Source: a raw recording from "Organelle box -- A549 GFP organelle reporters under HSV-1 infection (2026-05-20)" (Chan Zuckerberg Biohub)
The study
Live A549 human lung adenocarcinoma cells, each well carrying one GFP-tagged organelle marker, were left uninfected or infected with mCherry-tagged herpes simplex virus 1 (HSV-1) at MOI 3 and imaged by spinning-disk confocal.

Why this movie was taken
It is one of 9 uninfected control fields for this marker (well A5), to compare with 16 infected fields (well B5); nobody chose it for what it shows. Four panels of one field. Top left: GFP-tagged RPL36, a ribosome marker, as the archive's maximum projection, which may not span the cells' whole depth. Top right: label-free phase, reconstructed from brightfield. Bottom left: the virus's mCherry channel; no virus was added here. Bottom right: Hoechst (DNA). The last three are single planes. 8 frames, at 0 to 21 h, one every 3 h, timed from when virus was added to the infected wells; 0.349 µm per pixel. Cells can move, divide or detach unseen between frames. Fluorescence is reduced in size and shown with gamma 0.7 and fixed contrast, so the brightest parts can saturate. Bleaching, drift and focus are not corrected. Fields of one well may overlap and are not independent replicates.

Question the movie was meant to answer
Without virus, how do the RPL36 signal, the nuclei and the cell layer look over 21 h, and what, if anything, changes?

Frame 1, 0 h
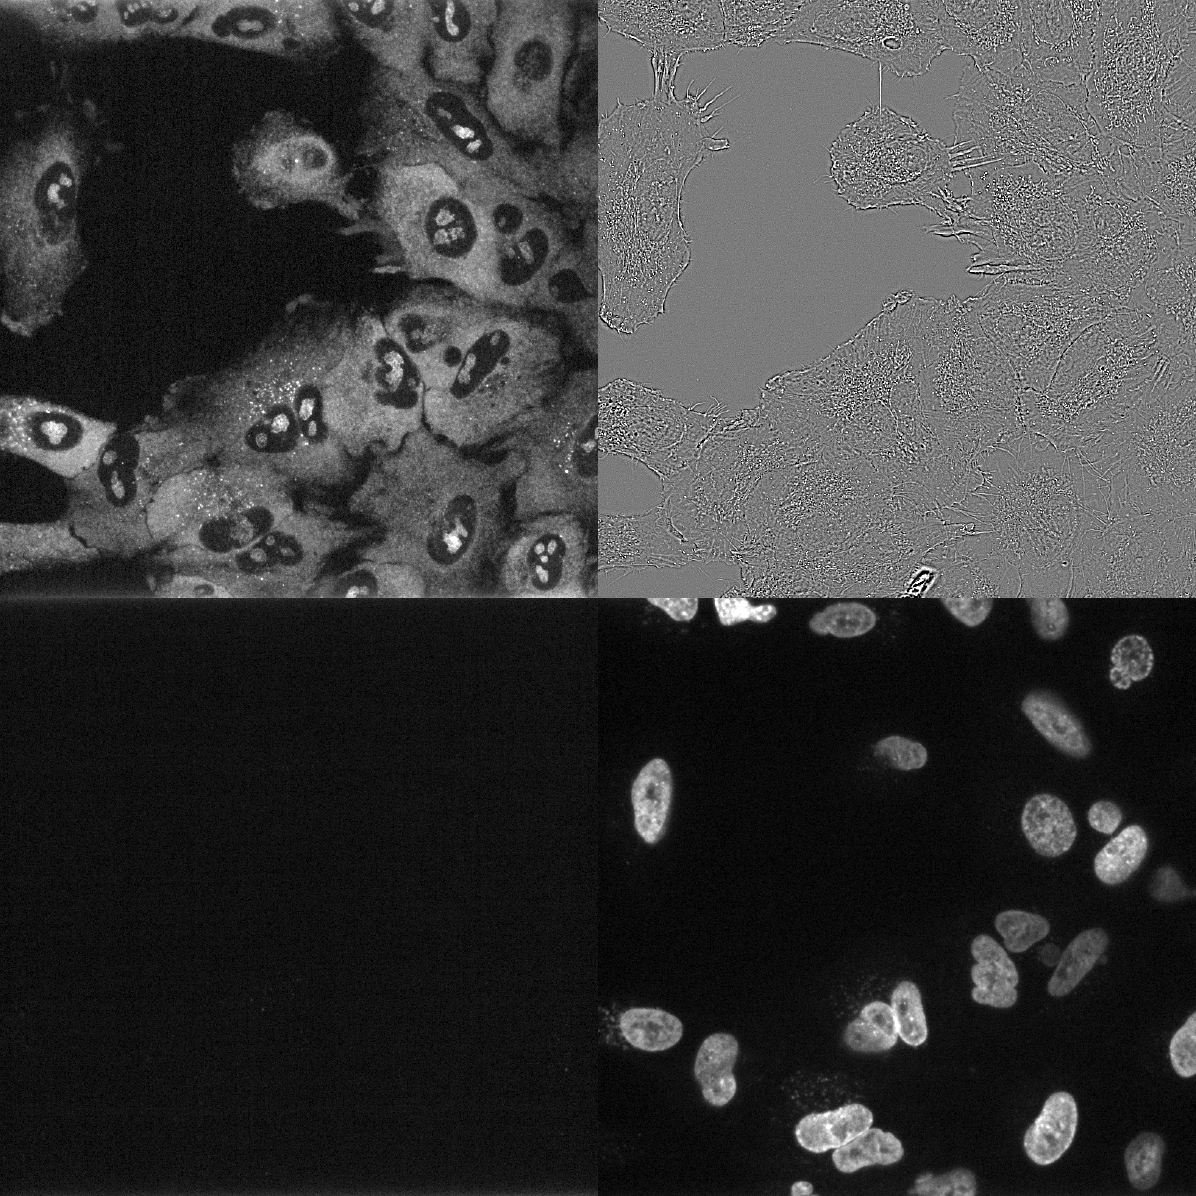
These A549 lung cancer cells are building and using ribosomes, and RPL36 marks both ends of that process. RPL36 is a protein of the large (60S) subunit. It is known to be made in the cytoplasm, imported into the nucleus, assembled with rRNA in the nucleolus and exported again within pre-60S particles. The steady state is visible here: RPL36 fills the cytoplasm with mature ribosomes and concentrates in nucleoli, while the nucleoplasm between them stays dark in most cells, as expected if subunits in transit are sparse. Several nucleoli sit in Hoechst-poor gaps in the chromatin. HSV-1 remodels the nucleus and takes over translation, so these virus-free cells provide the baseline, and the mCherry channel is essentially empty.

The layer is incomplete. Cells bordering a large gap extend spikes or retraction fibres, and a small cell in the gap is tethered to a neighbour by a thin, straight strand. Many nuclei are lobed, closely paired or accompanied by small satellite bodies, suggesting past division errors in this aneuploid line, though some pairs may belong to adjacent cells. No metaphase or anaphase is evident, but one round nucleus with a satellite, near the layer's upper corner, has chromatin beaded along its rim and no distinct RPL36 nucleolus; it is probably in prophase. Some cells carry perinuclear puncta in the RPL36 and Hoechst channels. Those beside a closely paired set of nuclei are faintly detectable in mCherry too, although bright nucleoli are not, so they are probably autofluorescent lysosomal granules rather than ribosome clusters.

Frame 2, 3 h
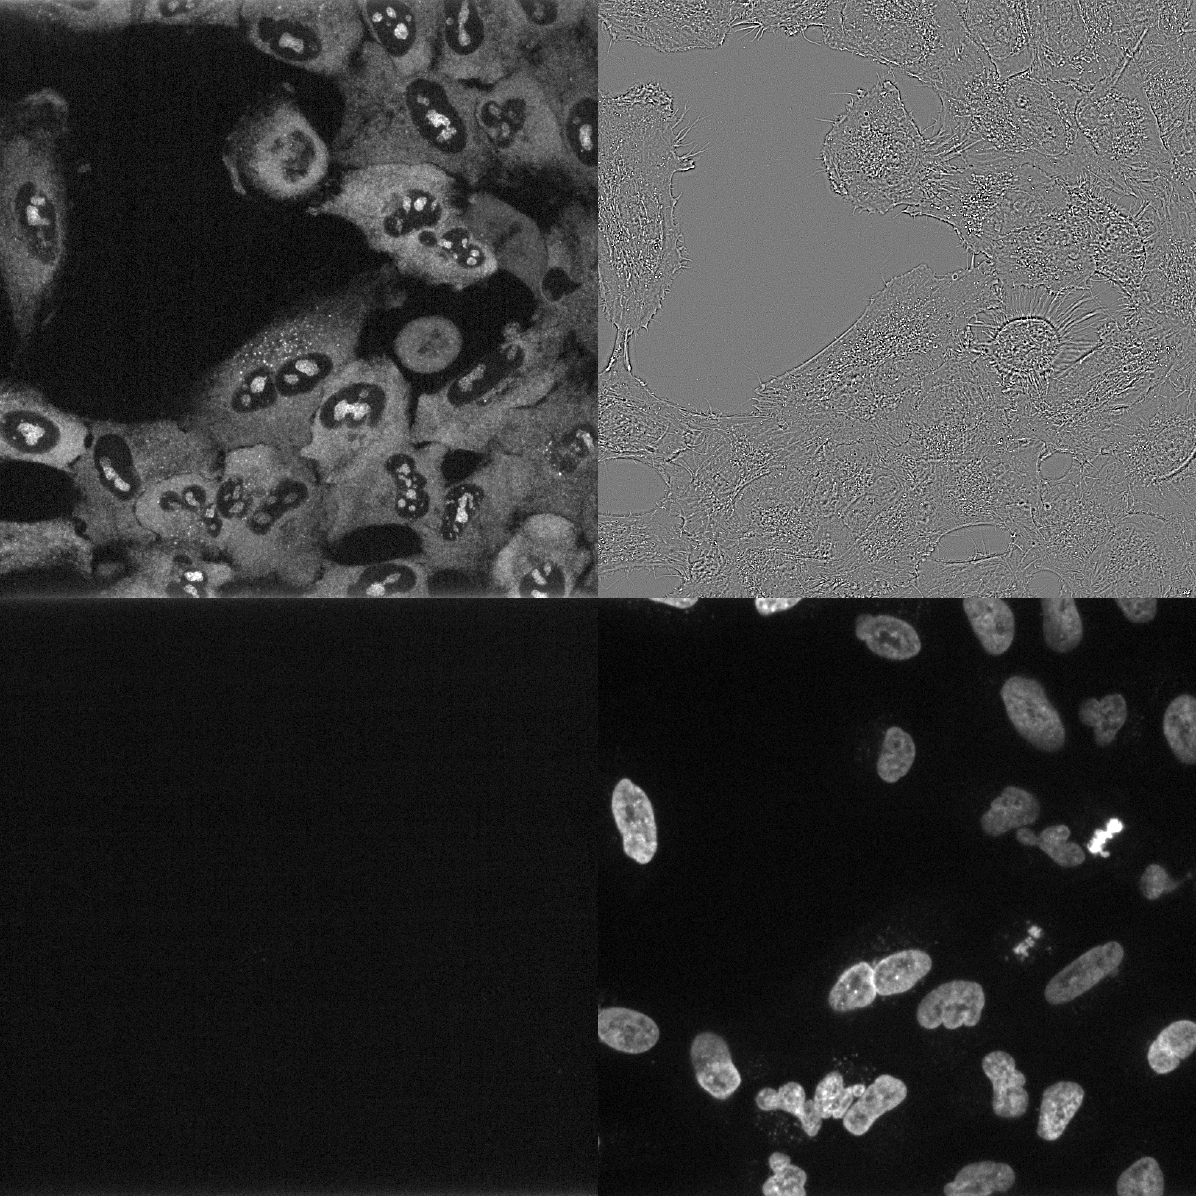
At least two cells are in mitosis and have temporarily lost their nucleoli, and others have probably just divided. In the lower half of the layer, a cell has rounded up on radial retraction fibres, with its chromosomes in an irregular, plate-like bar. RPL36 now spreads almost evenly through it, with no nucleolus or large dark nuclear zone. Other work gives the likely cause: Cdk1 shuts down rRNA transcription and most nucleolar proteins disperse once the nuclear envelope breaks down [PMC4449194]. A second, brighter chromosome clump lies in a smooth-edged cell whose RPL36 is equally even and dark only over the chromosomes, so it too is mitotic. It occupies the site of a bright oval nucleus and a small round companion.

Three divisions have probably been completed since 0 h. A strongly RPL36-positive cell that had one round nucleus now shows two lobed nuclei with several nucleoli. In the granule-bearing cell low in the sheet, a bright elongated nucleus has given way to two deeply lobed ones, and its Hoechst puncta now form two clouds, as if shared between daughters. Nearby, two coarse-textured nuclei with several nucleoli replace one large nucleus. Cell movement could mimic any one of these.

Around the gap, the small cell has lost its strand and joined its neighbours more broadly. The gap's area has hardly changed, and small openings have appeared elsewhere. Interphase nucleoli remain prominent and mCherry stays empty.

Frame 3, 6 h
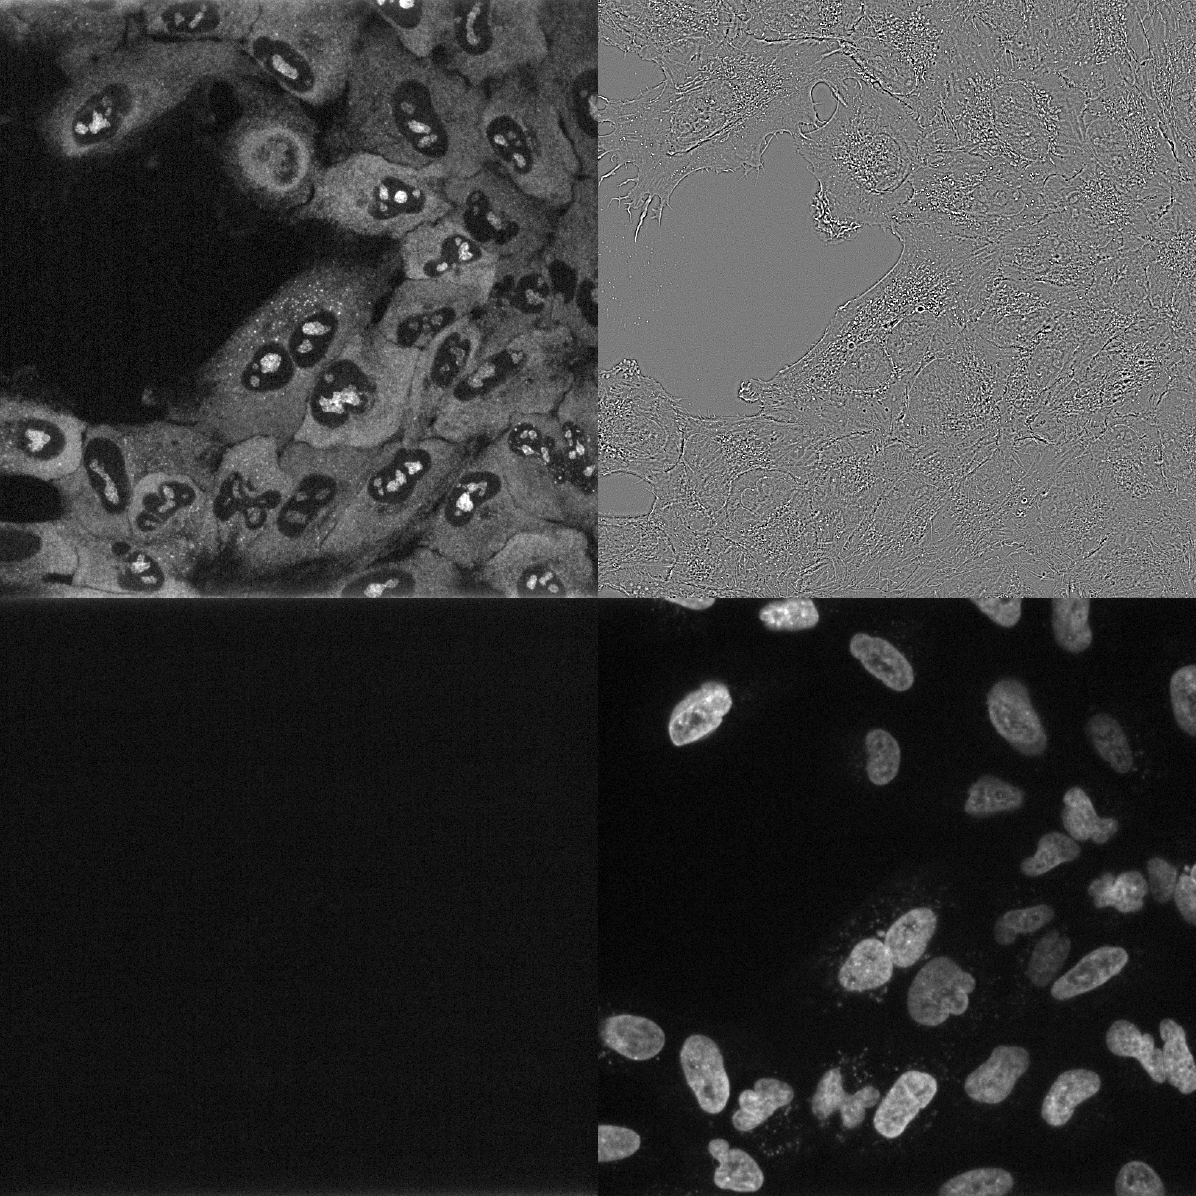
Both mitotic cells have probably left mitosis and restarted ribosome assembly. Where the rounded cell stood at 3 h, two smaller, Hoechst-dim nuclei now lie in flattened cytoplasm, each dark to RPL36 except for its nucleoli. These are almost certainly its daughters, their envelopes again excluding ribosomes. In other cells, falling Cdk1 activity lets rRNA transcription resume and nucleoli re-form. The brighter clump has gone without visible debris, and two lobed nuclei of similar Hoechst brightness, each with small nucleoli, now flank its site; they are its probable daughters. The two lobed nuclei sharing one bright cytoplasm at 3 h now sit in separate cells, strengthening the division reading, and the two deeply lobed nuclei low in the sheet likewise lie on either side of a cell border.

The cell at the gap's far side has probably crawled along it, its bright nucleus moving about 44 µm. It now reaches the upper sheet, leaving bare substrate and fibres behind. The gap has nevertheless shrunk by about a third. The opening beside the mitotic cell has closed, probably as its daughters and neighbours spread. Interphase nucleoli stay strong, and mCherry remains empty.

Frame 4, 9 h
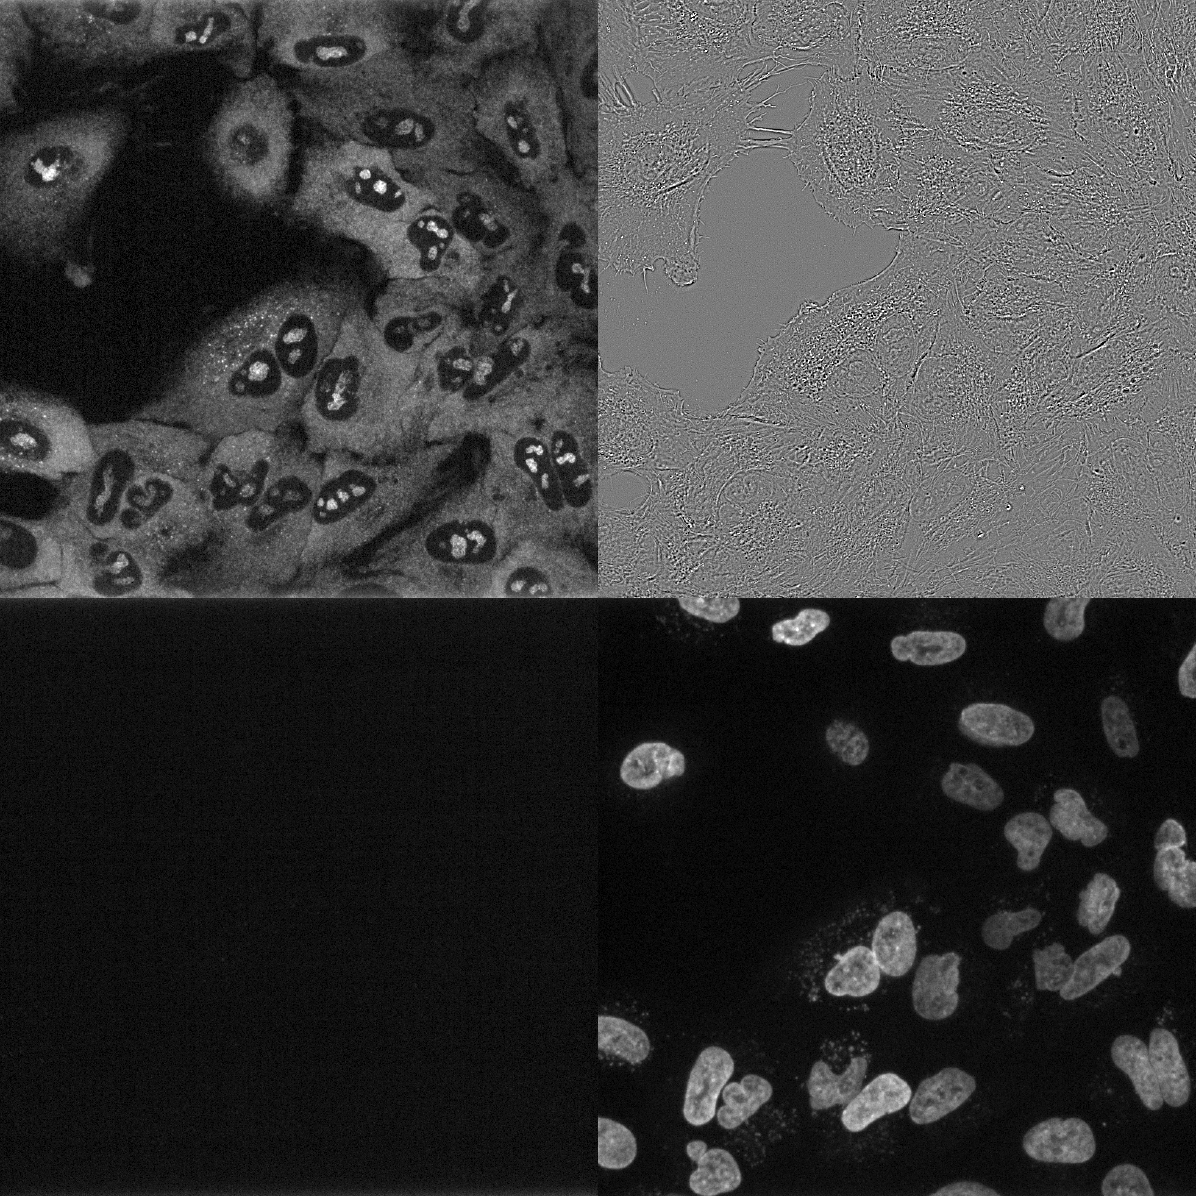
The cells at the gap are still crawling, and the bright-nucleus cell has reversed course. At 6 h it reached the upper sheet. Its nucleus has since moved about 25 µm back, and thin strands, probably retraction fibres, now stretch between it and the small cell. It also extends an RPL36-containing, bulb-tipped process into the gap, though a leading edge and a trailing tail cannot be told apart. The small cell has flattened and elongated, but its nucleolus remains faint. Despite this reversal the gap has shrunk by about another fifth, so local back-and-forth movement sits on top of net closure.

The two dim daughters stay in interphase with nucleoli. At the layer's opposite side, two strongly lobed nuclei now appear as smooth, elongated neighbours. Newly divided nuclei often smooth as they expand, but turning or cell exchange could look similar. No mitotic figure is visible.

Hoechst puncta have increased around the paired nuclei, roughly doubling, while the RPL36-channel puncta there have not. Probably dye is accumulating in existing lysosomes, although a focus shift could contribute. Nucleolar RPL36 persists in most cells, and mCherry remains empty apart from the faint granules of the paired-nuclei cell.

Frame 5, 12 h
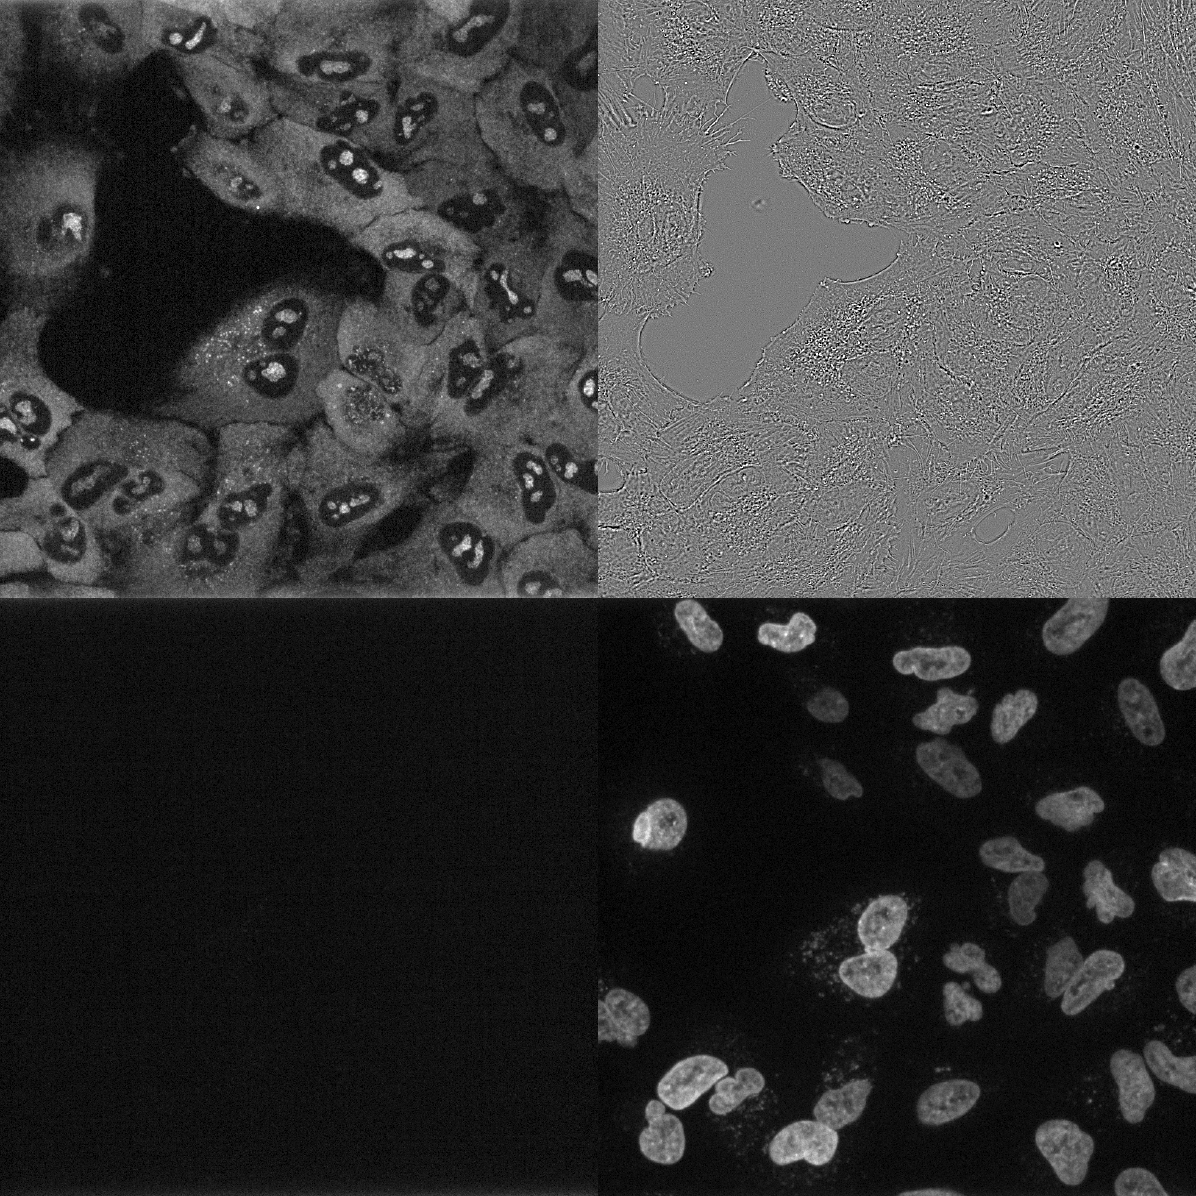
The cells are still proliferating, and a nucleus in the layer beside the paired-nuclei cell has probably just divided. Two small, lobed nuclei now occupy the place of the single notched nucleus seen at 9 h. RPL36 forms many small foci there, with only weak nuclear exclusion, fitting very early G1, when small prenucleolar bodies are known to assemble and coalesce into nucleoli [PMC5705821]. The foci could partly be cytoplasmic, projected over the nuclei: dividing cells also carry nucleolus-derived foci in the cytoplasm [PMC3347620].

The small cell at the gap has probably divided too: two dim nuclei in separate cytoplasms, each with a modest nucleolus, replace its one. A third division is likely above the sheet's central cells, where two lobed nuclei with clear nucleoli replace a large oval one. At the field edge below the gap, two adjoining nuclei now lie where one oval nucleus was, possibly a fourth. Mitosis itself fell between frames.

The bright-nucleus cell has moved its nucleus about 21 µm further from the upper sheet, lost its bulb-tipped process and met the lower sheet, closing that side of the gap. The strands to the small cell are gone, and bare substrate now reaches upward there. mCherry remains empty apart from the same faint granules.

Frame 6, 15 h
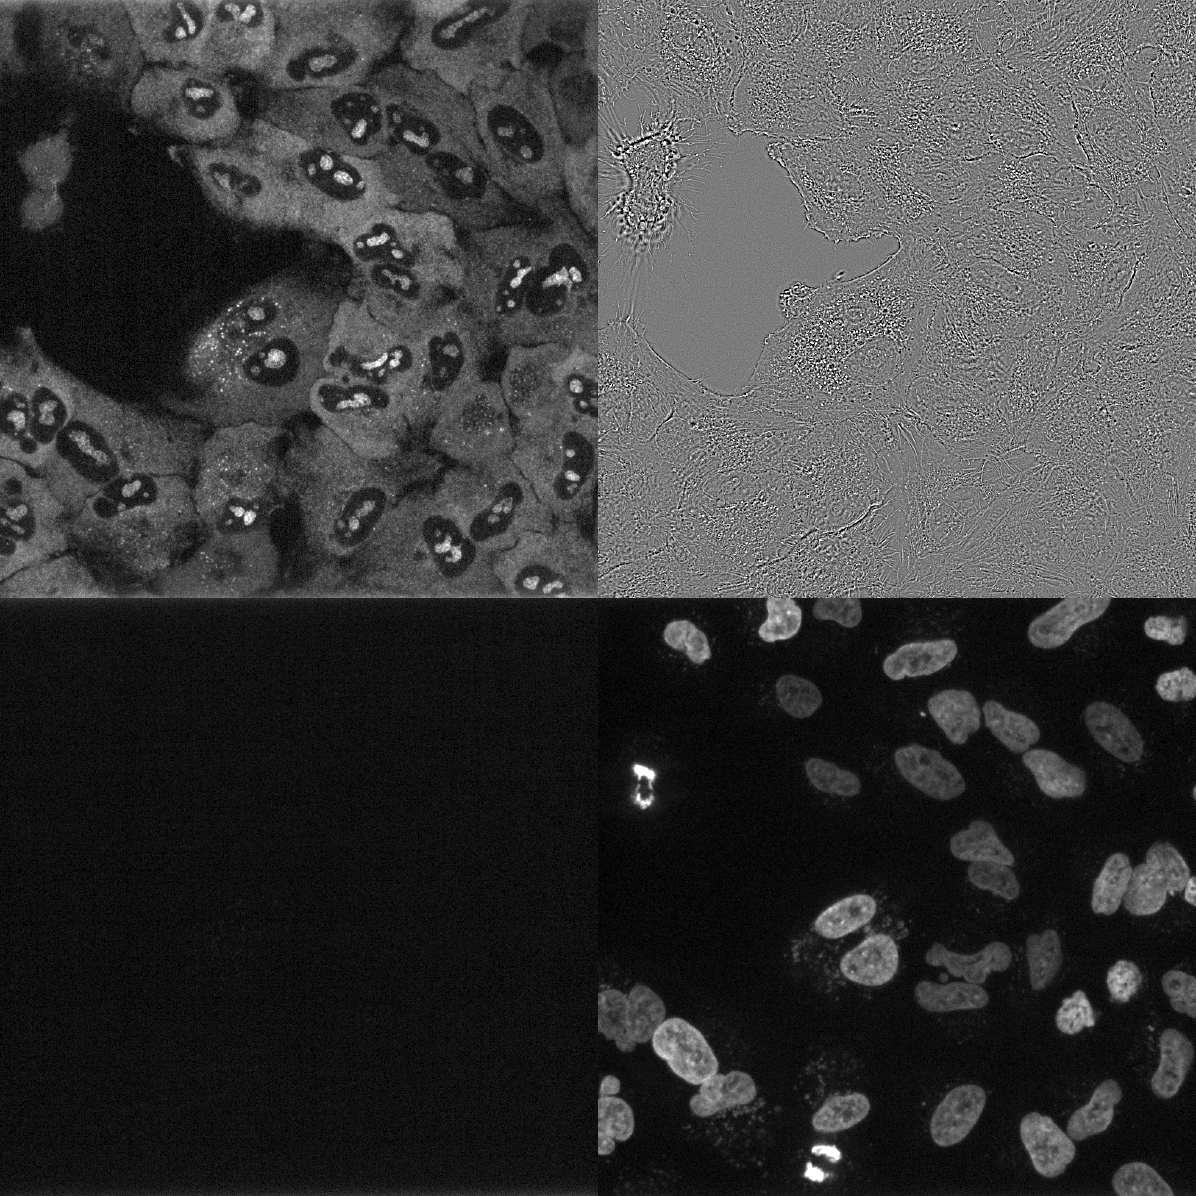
Several cells have divided in the same interval, which shows robust proliferation without virus. The bright-nucleus cell has rounded on dense retraction fibres, baring substrate around it, and is caught in anaphase. The gap's total area has barely changed from 12 h, so closure has stalled rather than reversed. The cell's RPL36-filled body narrows at a waist, probably a cleavage furrow, while chromatin strands still join its two chromosome masses. These are probably bridges or lagging chromosomes, fitting the division errors suspected at 0 h. A second anaphase lies at the layer's lower edge, its chromosome plates separating in cytoplasm without a nucleolus.

Two pairs of small, coarse-textured nuclei, one right of centre and one at the upper-right edge, are probably new daughters: they lack large nucleoli, and the central pair shows only fine RPL36 foci and little nuclear exclusion. The daughters beside the paired-nuclei cell were like this at 12 h. They now exclude RPL36 and carry large nucleoli, supporting the early-G1 reading. One remains misshapen, with a probable micronucleus alongside.

In the paired-nuclei cell, one nucleus has drawn away from its partner and no longer looks fully dark in RPL36, though its nucleolus persists. It may be tilting out of the layer, with ribosome-filled cytoplasm projected over it. mCherry remains empty apart from this cell's faint granules.

